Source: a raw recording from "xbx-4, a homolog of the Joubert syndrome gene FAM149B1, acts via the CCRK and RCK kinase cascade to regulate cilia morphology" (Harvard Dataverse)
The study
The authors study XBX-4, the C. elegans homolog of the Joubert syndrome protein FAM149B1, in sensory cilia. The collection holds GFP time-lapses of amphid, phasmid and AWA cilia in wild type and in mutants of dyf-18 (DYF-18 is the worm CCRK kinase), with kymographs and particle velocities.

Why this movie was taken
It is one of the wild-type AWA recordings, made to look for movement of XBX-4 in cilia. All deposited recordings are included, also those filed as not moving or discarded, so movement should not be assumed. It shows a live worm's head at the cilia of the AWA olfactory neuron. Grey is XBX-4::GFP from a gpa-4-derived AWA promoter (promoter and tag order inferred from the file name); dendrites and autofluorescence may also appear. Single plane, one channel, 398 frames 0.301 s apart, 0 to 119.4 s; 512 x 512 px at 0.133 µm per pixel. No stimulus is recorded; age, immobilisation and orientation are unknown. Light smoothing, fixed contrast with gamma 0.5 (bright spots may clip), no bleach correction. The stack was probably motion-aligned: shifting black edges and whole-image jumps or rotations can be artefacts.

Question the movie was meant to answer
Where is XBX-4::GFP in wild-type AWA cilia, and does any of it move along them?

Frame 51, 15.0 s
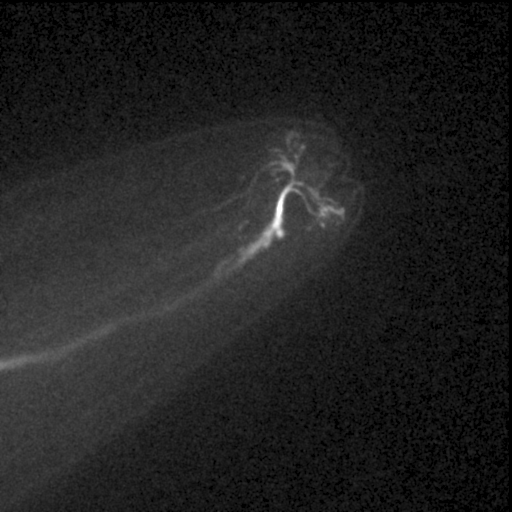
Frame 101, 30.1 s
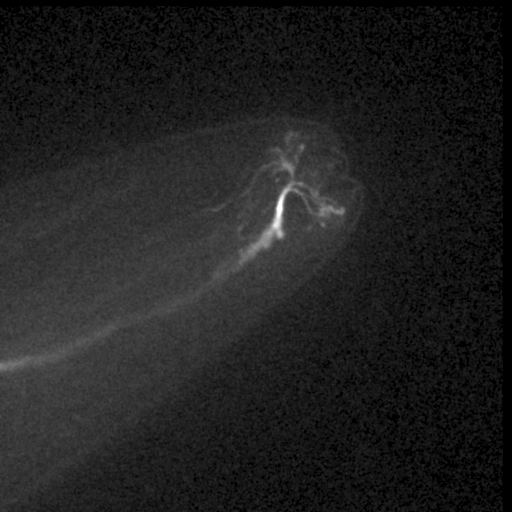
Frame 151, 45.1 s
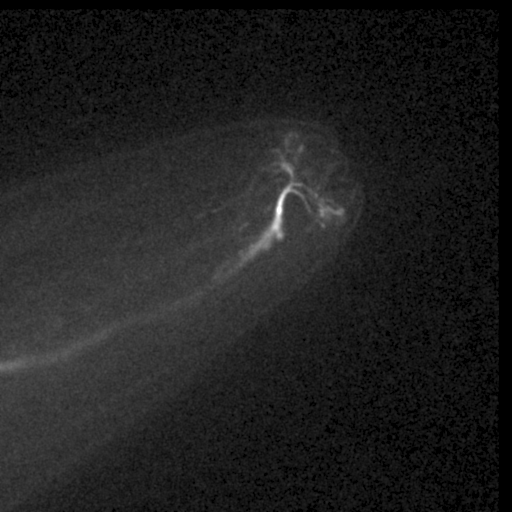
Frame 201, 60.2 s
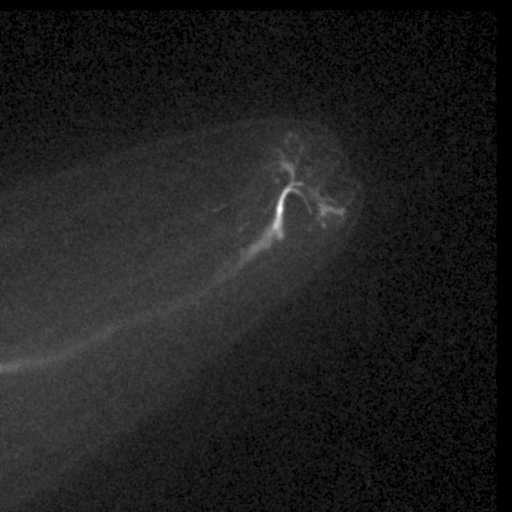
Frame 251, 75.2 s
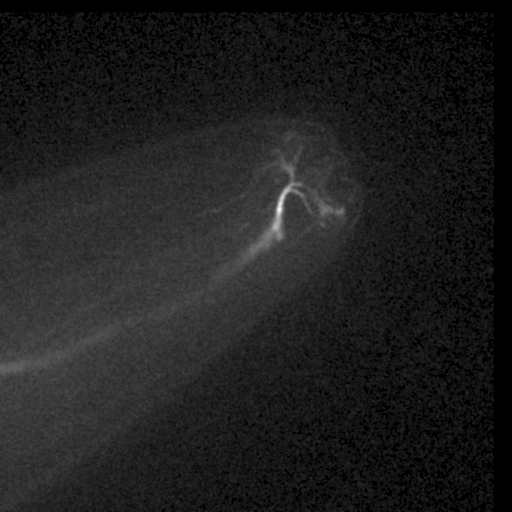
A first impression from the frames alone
A small share of XBX-4 probably moves outward through a large stationary pool. Seen, per the notes: faint patches and gaps, about 6 to 10% different from their surroundings, run toward the arch at about 0.5 to 1.1 um/s near 4, 14, 28, 38, 57, 61 and 78 to 83 s. The contact sheets are too sparse in time to show them. Known: these speeds lie in the range of C. elegans anterograde IFT, and IFT was reported in the AWA stalk. Inference: XBX-4, a Joubert-related protein, is occasional IFT cargo in AWA while most of it stays behind. The signal is weak, so confidence is moderate.

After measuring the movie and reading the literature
Joubert-protein homolog travels outward in a worm's cilium
In three of three wild-type worms where it could be tested, faint patches of XBX-4, the worm version of a Joubert syndrome protein, run outward along the trunk of a branched smell-sensing cilium, which looks like ordinary ciliary cargo transport and is what the movies were recorded to measure.

The AWA olfactory neuron ends in a cilium with a thick stalk that splits into fine branches. Does XBX-4::GFP move along it? In the upper stalk it does. Faint patches and gaps travel toward the arch at about 0.45 um/s, with outward bias in 10 of 10 ten-second blocks. None of 60 surrogates that keep blur and local time courses but break travel reaches the observed value, and the bias survives removal of lateral motion, width and tissue brightness.

Could processing have produced it? Alignment leaves sub-pixel sawtooth drift, but a simulated motionless cilium with that drift, bleaching and noise gives about zero. This movie is single-plane and, unlike most others, its metadata list no frame averaging; averaging three frames keeps the effect. Smoothing and blur are covered by the surrogates. Clipping flattens the brightest stalk and can hide movement there, not create a direction.

It repeats in 2 of 2 other testable wild-type animals, clearly in 055 (7/7 blocks) and weakly in 075 (7/7, two near zero); 078 could not be tested. In dyf-18 it is plain and slower in one animal (0.35 um/s) and undetected in the other, where the test has little power. With one animal and projected speeds, no mutant effect is claimed.

Evidence against a simple reading: the Fourier index is not significant in the middle third, six inward streaks also pass threshold, and the branch above the arch has a borderline bias.

The cause is untested. No IFT marker, motor mutant or free-GFP control is available. Anterograde IFT is the best inference because the IFT-B protein OSM-6 moves in the same stalk and very rarely in the branches (PMC11593760). The reader's 'small share of a stationary pool' is not supported: 6-7% contrast measures uneven flow, not the moving fraction, and nothing shows the rest is stationary. 'Occasional' is wrong; traffic runs throughout the 104 s analysed.

The segment below the mid-stalk spot shows no moving patches in 3 of 3 testable wild-type movies. In this one, late unclipped frames would have revealed an absolute signal of 0.01, about half of what the upper stalk needs. It is probably the dendrite end or ciliary base, which is ordinary. Arms past the arch are null only down to 5-10%.

None of the main finding is new: the deposit's record describes XBX-4::GFP movement in AWA cilia with kymographs and velocities. The paper could not be opened, so its numbers were not compared.

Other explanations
1. Drift, focus or alignment artefact: about 3%. For: whole-pixel alignment leaves sub-pixel sawtooth drift. Against: simulated static cilium about 0; effect unchanged after regressing local lateral shift, width and tissue brightness.
2. Noise or blur: about 1%. Against: 0/60 surrogates in each of four movies.
3. Vesicle or membrane traffic in the same neurite rather than IFT: about 10%. For: no marker. Against: dendrite paths null in the main movie with adequate power (+0.077 for 5% injected).
4. Movement of the fusion caused by overexpression: about 5%, untested; the transgene is cell-specific and not endogenous.
5. Clipping hides movement in the lower stalk: unlikely in late frames, open in early ones.

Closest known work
Nearest paper opened: PMC11593760. Same: directed movement in the AWA primary stalk, very rare in branches. Different: OSM-6 (IFT-B), endogenous. Left as new relative to it: XBX-4 as the moving protein, and that is already in the source deposit, so nothing remains new in the main finding.
PMC8692433 (source; tried, not openable): by its record, same protein, neuron, kymographs, velocities.
PMC6482063 (Maurya 2019; tried, not openable): cited in PMC11593760 for AWA stalk IFT analysis.
PMC9391949 (opened): XBX-4 regulates DYF-18; no movement in passages read.
PMC13126320 (opened): xbx-4 behaviour; no transport in passages read.
PMC3854969 (abstract only): Joubert protein ARL-13 and active transport in C. elegans cilia.

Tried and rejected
FFT quadrant index: same sign but not significant in the middle third; replaced by lagged correlation per block. wt 055 left arm: -0.047, 1/7 blocks, i.e. inward if anything, p = 0.16; right tip +0.068, 6/7, p = 0.03; neither relied on. wt 075 dendrite -0.02, 1/7. wt 075 right arm, full wt 055 arm and dyf-18 038 dendrite paths left the registered crop (NaN); only the 055 arm was redone. dyf-18 027 loop: traced in the opposite sense first, then flipped to match (+0.169, 6/7); its polarity is therefore not independent evidence. Time-shuffled baselines of the upper stalk are slightly negative (-0.017; late -0.025 to -0.047), so the 6-7% figure is approximate. dyf-18 037 not opened (limit of five).

